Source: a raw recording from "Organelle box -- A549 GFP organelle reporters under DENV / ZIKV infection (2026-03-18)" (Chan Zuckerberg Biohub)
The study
Live A549 human lung adenocarcinoma cells, each well carrying one GFP-tagged organelle marker, were imaged in 3D every 6 hours on a spinning-disk confocal. Conditions were two uninfected replicate wells, a Dengue-virus well and a Zika-virus well.

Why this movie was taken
It is one uninfected control field (well A4) among 17 control fields (wells A4, B4) for this marker, for comparison with 9 Dengue and 9 Zika fields. No virus was added here. Left panel: GFP-tagged ATG101, a marker for autophagosome formation sites, as a maximum projection that may not span the whole cell depth, reduced in size, shown at gamma 0.7 with fixed contrast; the brightest parts can saturate. Right panel: the same field in label-free phase reconstructed from brightfield, one plane. Scale 0.353 µm per pixel. Only 4 frames, at 0, 6, 12 and 18 h after the first; cells can move, divide or detach unseen between them. No correction for bleaching, drift or focus. No channel reports nuclei, membrane or infection. Fields of one well may overlap and are not independent replicates. The field was not chosen for what it shows.

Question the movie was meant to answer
How do the ATG101 signal and the shape, number and position of uninfected cells compare across the four time points, as a baseline for the infected wells?

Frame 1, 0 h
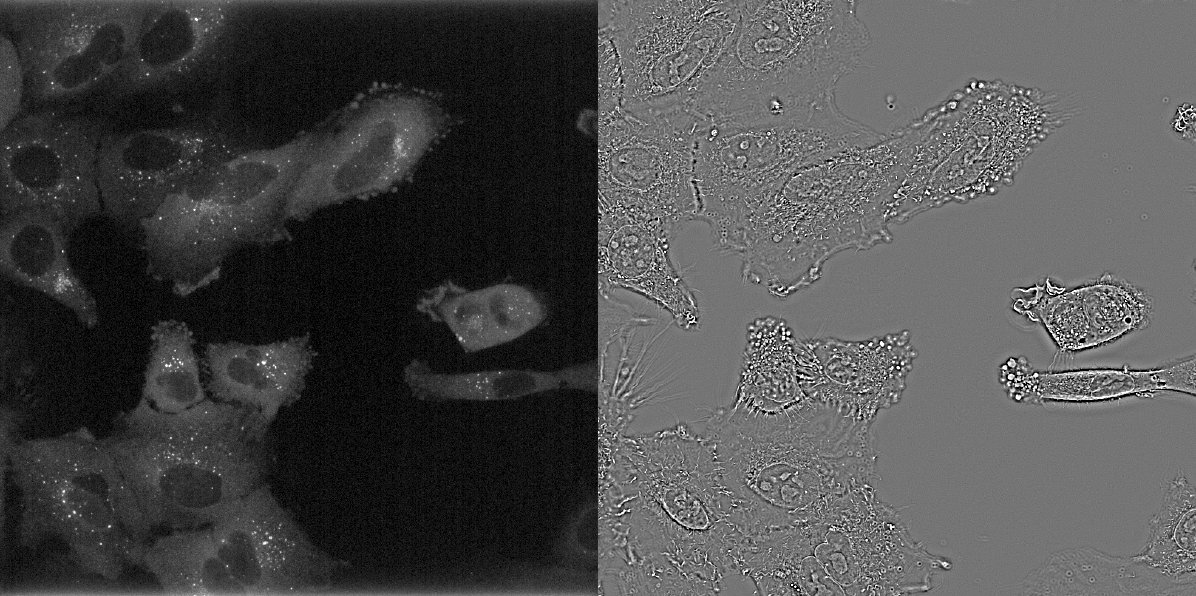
These A549 cells carry GFP-tagged ATG101, a subunit of the ULK1 complex that helps start autophagy. From other work, ATG101 binds and stabilises ATG13 [PMC3330011] and acts with ULK1 and FIP200. Most of the complex is dispersed in the cytosol, and some gathers transiently at sites on or near the ER where autophagosomes form. Nutrient and stress signals, largely through mTORC1 and AMPK, set how often this happens. Dengue and Zika viruses remodel the ER and interact with autophagy, so this virus-free well asks how much ATG101 and cell shape vary on their own.

The cells now look to be in a basal state: each has a diffuse cytosolic pool, largely kept out of the nucleus, plus discrete puncta. Puncta number and size differ between neighbours, and in several cells they crowd to one side of the nucleus. Some are probably initiation sites, but the larger juxtanuclear ones could be endolysosomal or aggregated tag, since a single image cannot show turnover.

The cells form loose epithelial islands over roughly half of the substrate. Spread cells have broad, thin margins, while several edge cells carry small blebs or retraction fibres. A compact body apart from the islands holds two nuclei, so it is either a pair of cells or one binucleate cell. Its cytosol is among the brightest in the field, through more ATG101, greater thickness or both.

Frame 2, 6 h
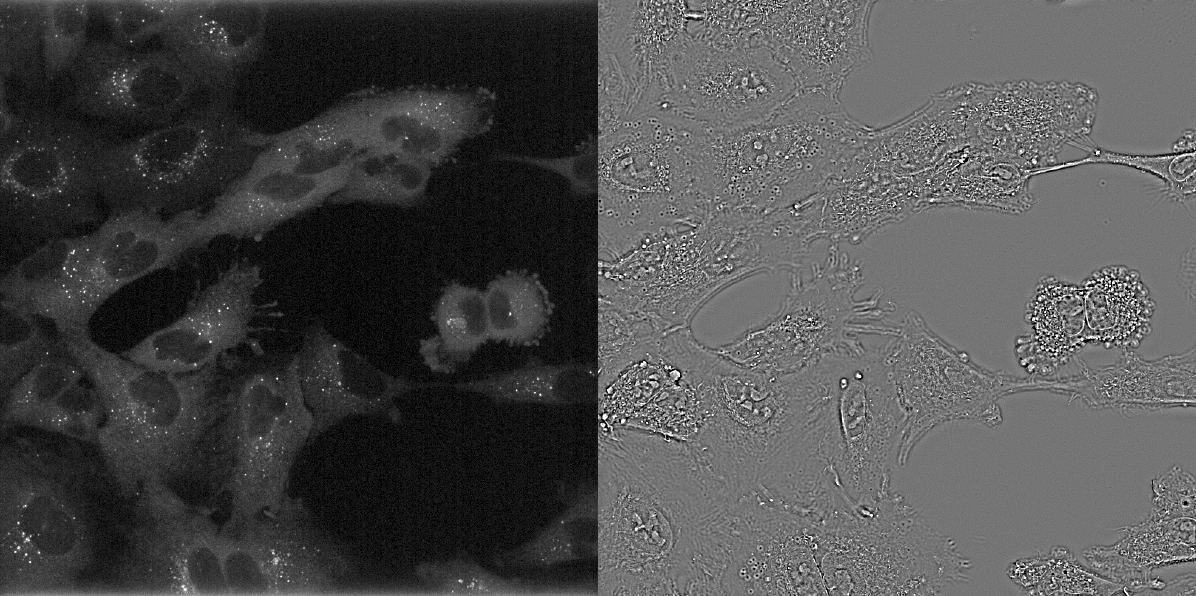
The cells keep the same basal ATG101 pattern while the epithelial islands rearrange and cover more substrate, now nearly two thirds of the field. Most still combine a diffuse cytosolic pool with puncta beside or around the nucleus, with no consistent field-wide shift. In two cells of the upper island, puncta that already flanked the nucleus at 0 h now encircle it more evenly. Persistence of the pattern fits ongoing basal autophagy, but individual puncta cannot be followed across 6 h, so it says nothing about flux.

Cells now bridge the upper and lower islands, enclosing an oval of bare substrate, probably through actin-driven spreading and migration. A cell beside it extends finger-like fibres, either protrusions or adhesions left by retraction. Isolated cells now reach the islands through thin processes.

The compact pair now forms two blebbing lobes, each with a nucleus and a boundary between them, which favours two cells over one binucleate cell. Since two nuclei were present at 0 h, any division that made them probably predates filming. The upper strand's tip goes from two nuclei to four, and the field from about 17 to 27. A549 populations double in roughly a day [PMC7781920], so division alone is unlikely to explain a rise this fast, and cells probably also moved in.

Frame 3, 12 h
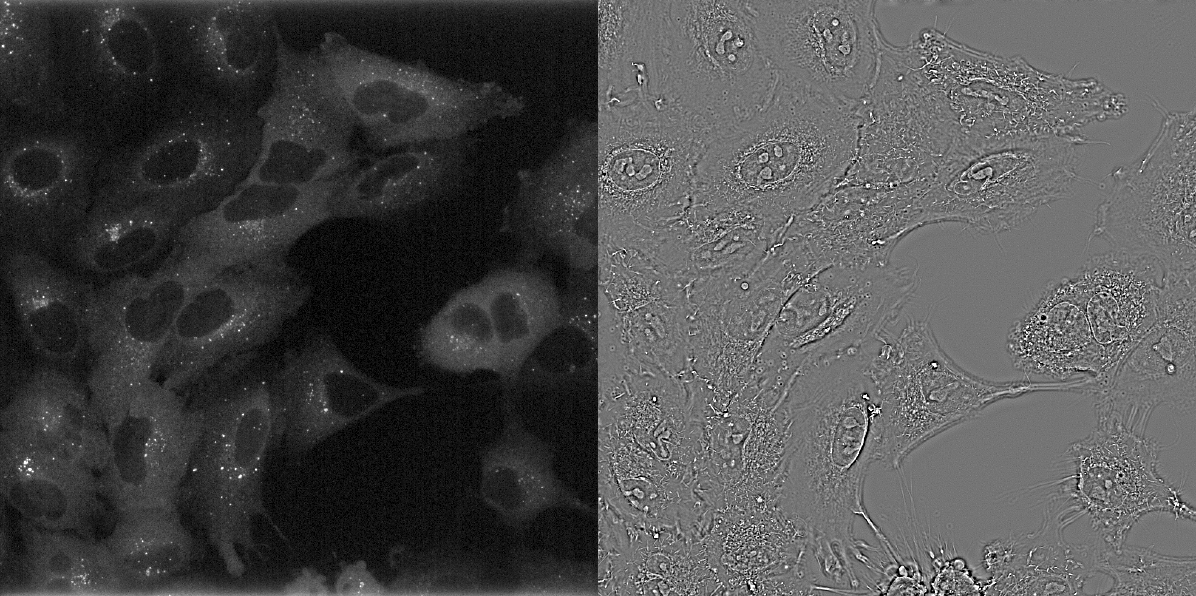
The islands consolidate into a more continuous sheet while keeping the basal ATG101 pattern. Cells now fill the oval gap, and the cell that bore finger-like fibres probably lies against its neighbour with a broad margin facing open substrate. That outcome suits lamellipodial spreading, although the 6 h gap hides the route. The crowded upper strand also loosens as its cells broaden.

The blebbing pair has flattened into a smoother outline and spread over about 40% more area, consistent with re-adhesion and arguing against death. Its two nuclei still sit together without a clear cytoplasmic boundary in the ATG101 signal, but the notched, two-lobed outline at 6 h still favours two cells in close contact. At the lower edge, two other cells are rounded and blebbing, with long retraction fibres reaching toward their neighbours. They may be rounding for division, re-spreading after it or detaching.

ATG101 puncta redistribute cell by cell: both perinuclear rings are sparser and weighted to one side, while a nearby cell has a tight juxtanuclear cluster. Dynein-driven gathering of endolysosomes could produce such a cluster, as could grouped initiation sites. Puncta across the field stand out from the cytosol about as strongly as at 6 h, so general bleaching is an unlikely cause of the thinner rings. Focus or turnover could still explain them.

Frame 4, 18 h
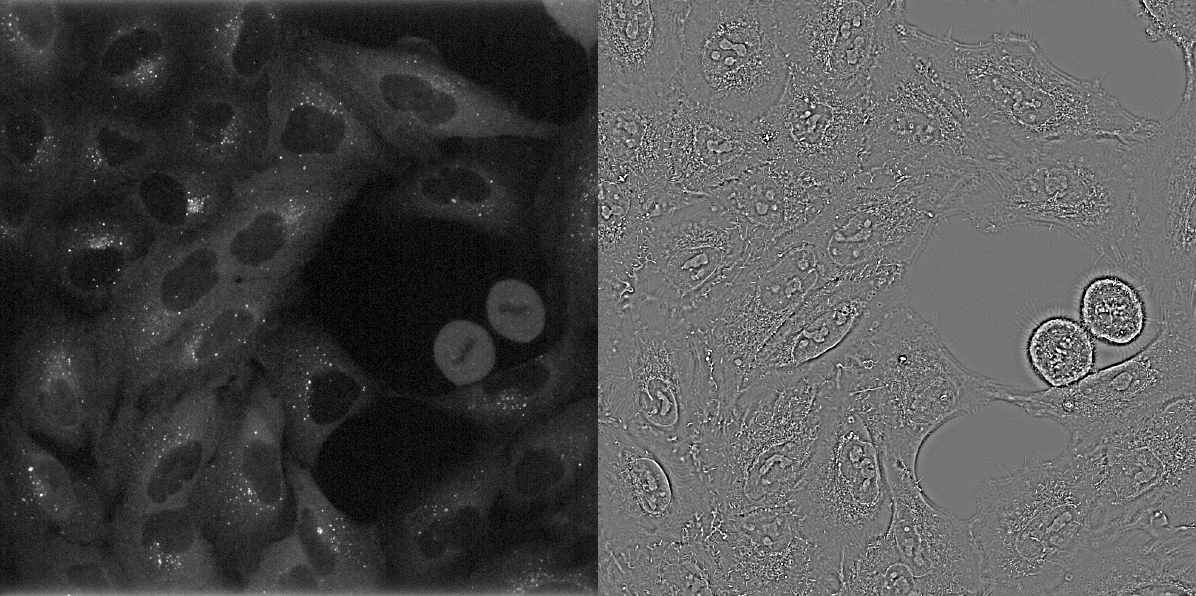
The compact pair has entered mitosis almost in step: both cells are rounded, about 22 µm across, and each shows a dark central bar about 12 µm long where condensed chromosomes exclude ATG101, consistent with a metaphase plate. The bars lie at roughly 60° to each other, each near its own cell's centre, so these are two dividing cells rather than one in anaphase, and probably sisters. Two nuclei were already there at 0 h, so their birth probably predates the movie, which fits a cycle of roughly a day.

ATG101 fills both cells almost evenly, as expected once nuclear envelopes break down, and clear puncta are gone. Elsewhere CDK1 phosphorylates ULK1 and ATG13, with opposite conclusions about whether initiation is repressed [PMC7138195] or promoted [PMC7282624]; dispersal or depth could also hide puncta. Loss is not universal: an anaphase cell in the other control well keeps several. The pair outshines most neighbours but is no brighter than when flattened at 12 h, so rounding alone does not explain its signal.

Interphase neighbours keep scattered and juxtanuclear puncta, so the basal pattern persists. In the upper-left sheet three nuclei have become about six, and the two ringed cells are no longer recognisable, probably through division unseen between frames, arrivals or both. Spread cells occupy the lower edge where two were rounded. Cells now cover over 80% of the field, leaving bare openings, two of them separated by a thin bridge.

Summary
ATG101 helps ULK1, ATG13 and FIP200 start autophagosomes, normally on or near the ER. Throughout the movie, interphase A549 cells kept a diffuse cytosolic ATG101 pool, largely excluded from nuclei, plus scattered or juxtanuclear puncta. This fits ongoing basal autophagy, though some puncta may be endolysosomal or aggregated tag, and flux was not measured.

At 0 h the cells formed loose islands, and several edge cells blebbed. By 6 h they bridged the islands around an oval gap, and puncta that flanked two upper nuclei encircled them more evenly. By 12 h cells had filled that gap, the rings had thinned and the crowded upper strand had broadened, probably by actin-driven spreading and migration. By 18 h a nearly continuous sheet surrounded the remaining bare substrate.

A compact pair, followed by position, had two nuclei at 0 h, blebbed as two lobes at 6 h and flattened by 12 h. At 18 h both cells were rounded, with chromosome plates and almost uniform ATG101, indicating near-synchronous mitosis.

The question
The movie answers this partly. In all four frames, interphase cells share the diffuse-plus-punctate pattern, with large differences between neighbours. Detected puncta stay at about 12 to 16 per 1000 µm² of cell area, slightly lower late as cells spread; other control fields show no shared trend. The 18 h mitotic pair lacks clear puncta, so infected wells should be compared by cell-cycle state. Shape shifts from blebbing, loosely grouped cells (0 h) to broad, joined cells (12 and 18 h), as cover rises from about half to over 80% of the field; three other control fields also fill in. Visible nuclei rise from about 17 to 27, 26 and 30. The early jump is too fast for division alone at a roughly daily doubling, so cells probably also entered the field. Projection depth and focus remain uncontrolled, so these puncta counts are a rough guide, and one field cannot represent all controls.

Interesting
1. The paired cells reach a metaphase-like state nearly together. They are probably sisters with inherited cell-cycle timing; related cells in other lines show correlated cycle lengths [PMC7018508], although chance is possible. I am confident of mitosis, moderately so of sisterhood. Imaging every 10 minutes with a histone marker, then comparing sister and unrelated intervals, would test this.

2. The two mitotic cells have lost their clear ATG101 puncta, whereas an anaphase cell in the other control well keeps several. Initiation-site assembly may be suppressed in mitosis, as reported with ATG13 and WIPI2 [PMC7138195], with the remaining puncta being longer-lived endolysosomes or aggregates; alternatively, puncta may be dispersed or lie outside the projected depth. The loss is clear in two cells, its generality and mechanism uncertain. Full-depth stacks with FIP200, WIPI2 and a lysosome marker, followed through mitosis with and without CDK1 inhibition, would separate these.

3. Edge blebbing becomes less common as the sheet forms, although two rounded cells still bleb at the lower edge at 12 h. Cells may be recovering from plating or handling, or contact and adhesion may lower cortical contractility; division can also cause blebs. Confidence is low, because blebs are brief and sampling is sparse. Varying time after plating and density, with ROCK inhibition and fast imaging, would distinguish these and show whether blebbing is a poor infection readout.

